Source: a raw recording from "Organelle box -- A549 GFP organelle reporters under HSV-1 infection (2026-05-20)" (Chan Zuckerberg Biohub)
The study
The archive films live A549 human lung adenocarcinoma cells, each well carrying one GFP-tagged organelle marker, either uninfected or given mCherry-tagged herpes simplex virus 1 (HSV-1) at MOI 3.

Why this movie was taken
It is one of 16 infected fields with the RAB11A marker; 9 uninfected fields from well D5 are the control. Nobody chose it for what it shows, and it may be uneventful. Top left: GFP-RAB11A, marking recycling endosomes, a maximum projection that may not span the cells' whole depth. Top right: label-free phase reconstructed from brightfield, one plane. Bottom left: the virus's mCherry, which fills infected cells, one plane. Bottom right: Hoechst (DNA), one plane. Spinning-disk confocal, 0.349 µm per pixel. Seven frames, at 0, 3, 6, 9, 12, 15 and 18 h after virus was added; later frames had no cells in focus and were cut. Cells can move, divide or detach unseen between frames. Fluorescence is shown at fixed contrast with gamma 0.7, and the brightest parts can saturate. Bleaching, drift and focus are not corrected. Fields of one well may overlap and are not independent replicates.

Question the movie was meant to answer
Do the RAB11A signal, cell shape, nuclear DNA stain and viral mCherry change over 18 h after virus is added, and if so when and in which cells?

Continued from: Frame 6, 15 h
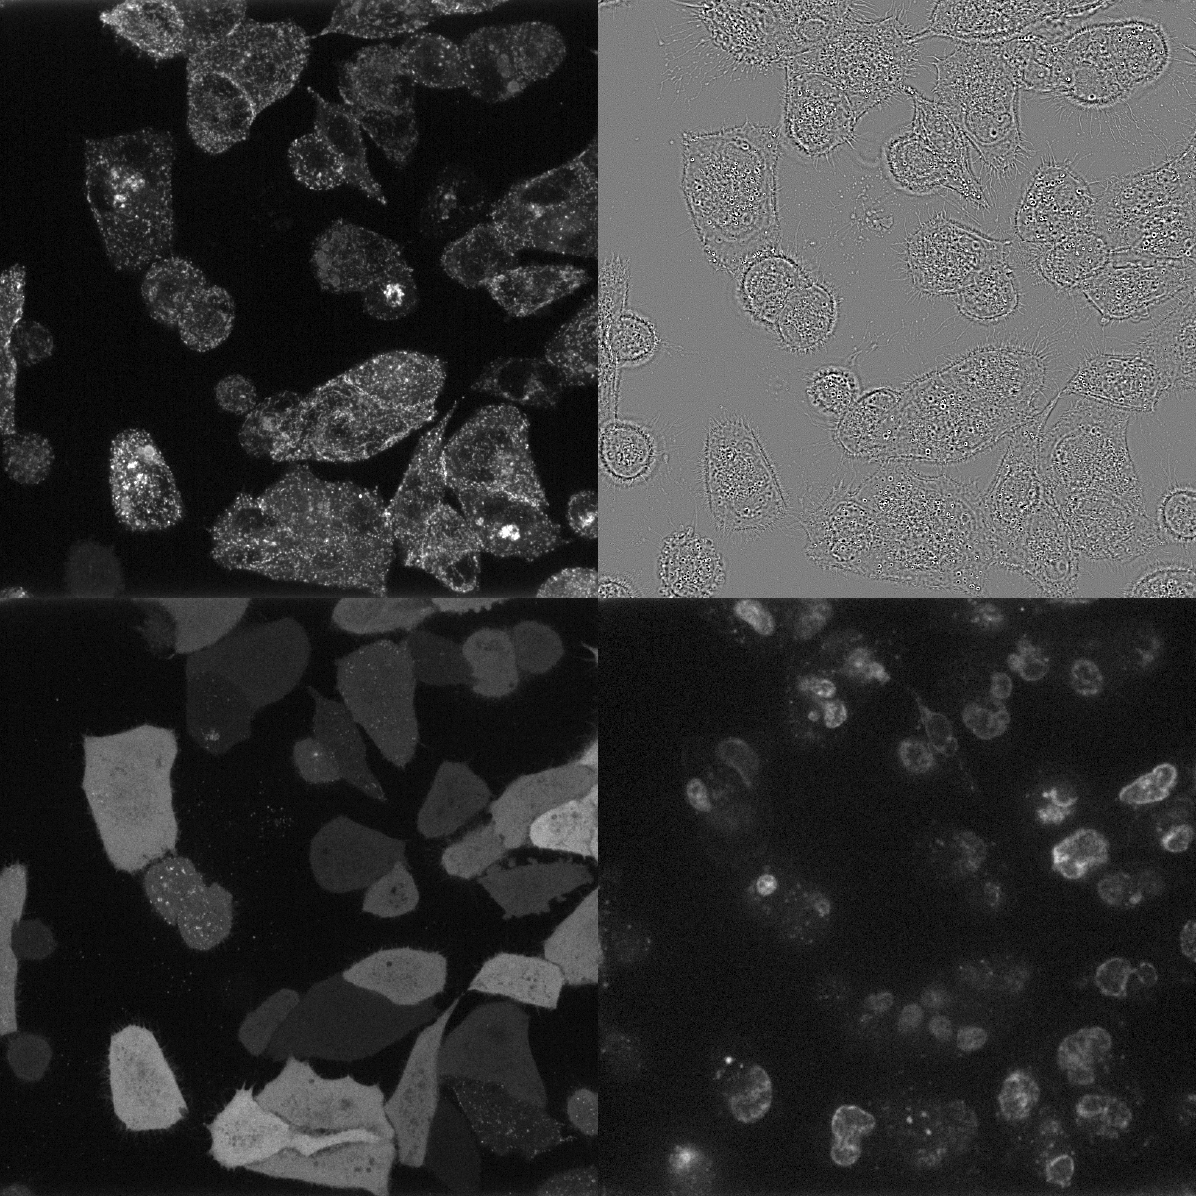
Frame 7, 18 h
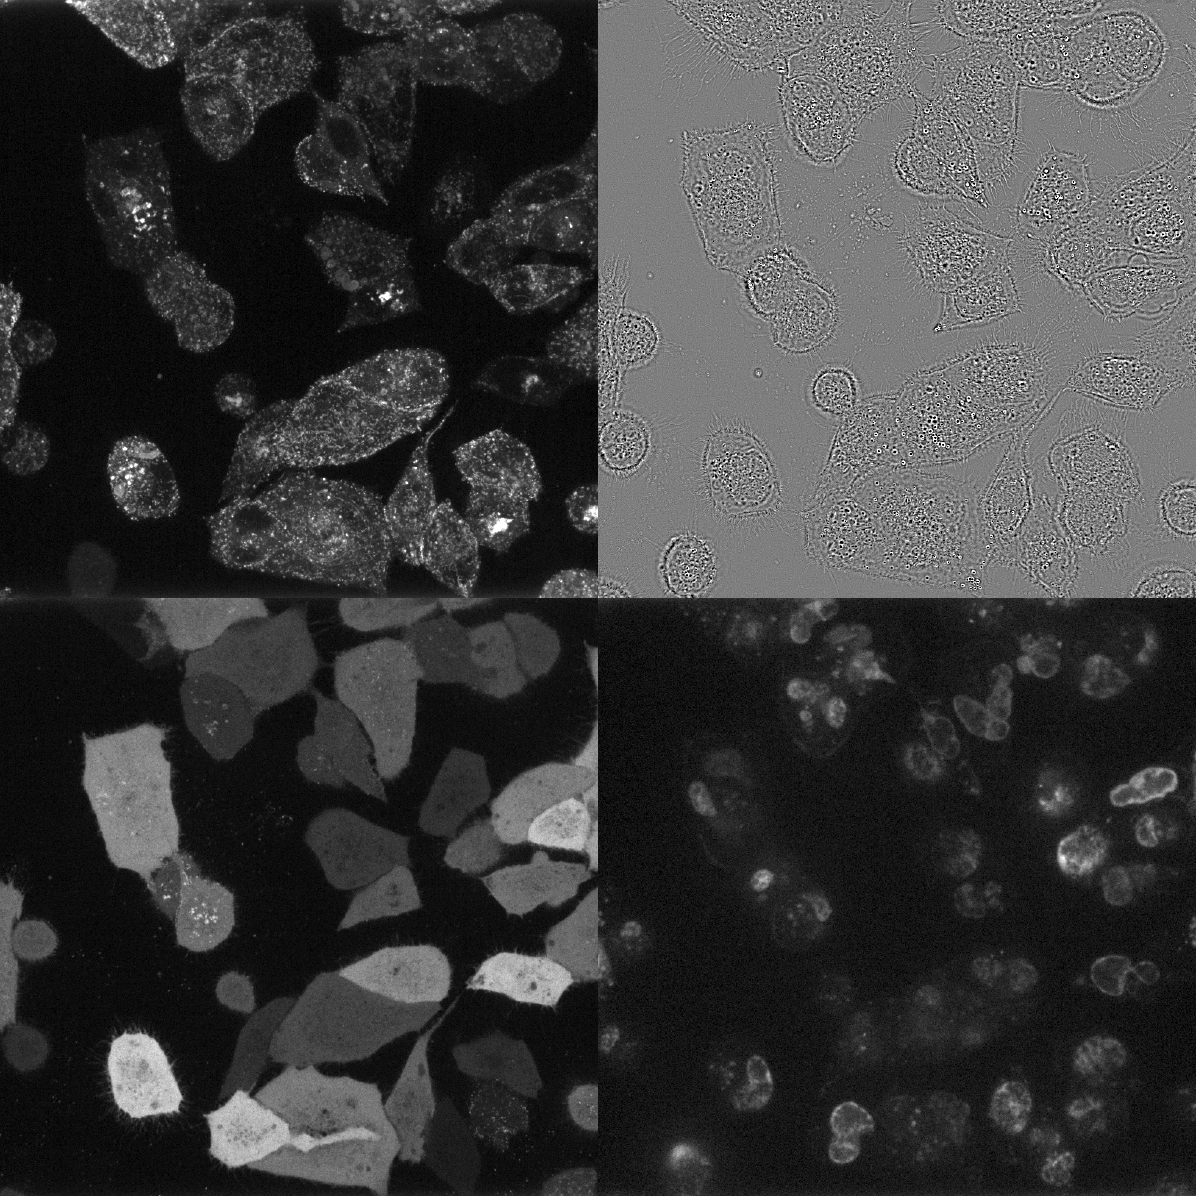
Viral gene expression is still climbing, but unevenly: mCherry rises sharply in the isolated lower cell and in many formerly weak cells, and by about a third in the large isolated cell. The first positive cell, by contrast, has gained nothing since 12 h and has shrunk, perhaps because it is furthest through infection. The small cell that compacted while dark, and held only a trace at 15 h, is now strongly mCherry-positive. Its shape change therefore preceded detectable reporter, which suggests that early infection may have caused it and that some dark cells were already infected. The cell with condensed DNA remains negative.

The speck-bearing pair now differs clearly in mCherry across a sharp boundary, so the cytoplasmic mixing considered at 15 h is unlikely.

RAB11A clusters persist in the strong expressers, and the small rounded cell has gained one. The isolated lower cell contracts by about a fifth, leaving fine fibres, as its nucleus narrows, perhaps squeezed by swollen membranes or tilted. A weak expresser at lower right also shrinks around an intense cluster, so clustering does not simply follow reporter level. Elsewhere two positive cells respread, so shape loss can reverse even this late. Peripheral chromatin persists. Uninfected sheets have by now nearly closed, with no comparable clusters or hollowed nuclei, which supports attributing these changes to infection.

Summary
A549 cells recycle membrane through RAB11A endosomes while adhesions hold the epithelial sheet flat; HSV-1 takes over their nuclei and may borrow the recycling membranes. At 0 h the cells are spread, with punctate RAB11A and no mCherry. By 3 h edge cells compact, gaps open and RAB11A outlines many borders, still without detectable reporter. Viral expression is clear in one cell at 6 h, with fainter signal in several others, in about twenty at 9 h, in most by 12 h and nearly all by 15 h, and is still rising in many at 18 h. This staggering probably reflects differences in viral dose, entry or host state. The sheet breaks into islands by 9 h, but many strong expressers stay spread. Chromatin becomes rimmed around pale interiors, first in the brightest 6 h cell and in many by 12 h, as expected if replication compartments displace it. RAB11A gathers into coarse clusters in some cells from 12 to 18 h; others remain punctate.

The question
Largely answered. mCherry is absent at 0 and 3 h, present from 6 h, and nearly universal but unequal at 15 and 18 h. Cells contract from 3 h, including cells without detectable reporter, so shape does not simply track mCherry: cell cover falls from about 90% to 55%. In three uninfected fields it rises instead, from about 65-75% to near confluence by 18 h in the two best measured. Hoechst redistributes toward nuclear rims from 6 h and more widely from 12 h, unlike uninfected nuclei; overall dimming is not interpretable, since uninfected nuclei dim too. RAB11A moves toward borders at 3 to 6 h, then clusters in a subset from 12 h, including weak expressers. Two other infected fields also contract, and the one examined closely also develops rims and clusters, whereas the uninfected fields form no comparable clusters, only ordinary juxtanuclear foci. This supports an effect of infection, although each condition is a single well.

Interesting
RAB11A clusters appear in a small cell at 12 h and coincide with holes in its mCherry by 15 h. They could be swollen recycling or viral assembly membranes, or stress vacuoles. In other work on HSV-1, early endosomes gather beside the nucleus with viral glycoprotein and later spread again (PMC7948757), which fits clusters that come and go. The clustering is clear, its cause uncertain. Electron microscopy of the same cells, with tagged capsids and glycoproteins, would test this.

One edge cell rounds by 6 h with a bare trace of mCherry and appears respread and positive at 9 h; another compacts while dark at 12 h, shows a trace at 15 h and is strongly positive at 18 h. Early infection might loosen adhesion, in some cells reversibly, before the reporter is obvious. I am moderately sure of the first cell's identity and surer of the second's. Imaging every few minutes with an immediate-early reporter would test this.

A positive and a dark neighbour at 6 h become one outline with equal mCherry from 9 h onward. Fusion is plausible, overlap possible; a mixed culture with two cytoplasmic dyes would tell.

Many nuclei are lobed or split, and some cells contain Hoechst specks, already at 0 h and in the uninfected well, so these are features of the culture rather than infection. Failed division, engulfed debris, dye toxicity or mycoplasma could explain them; lamin staining, unstained controls and a mycoplasma PCR would help.

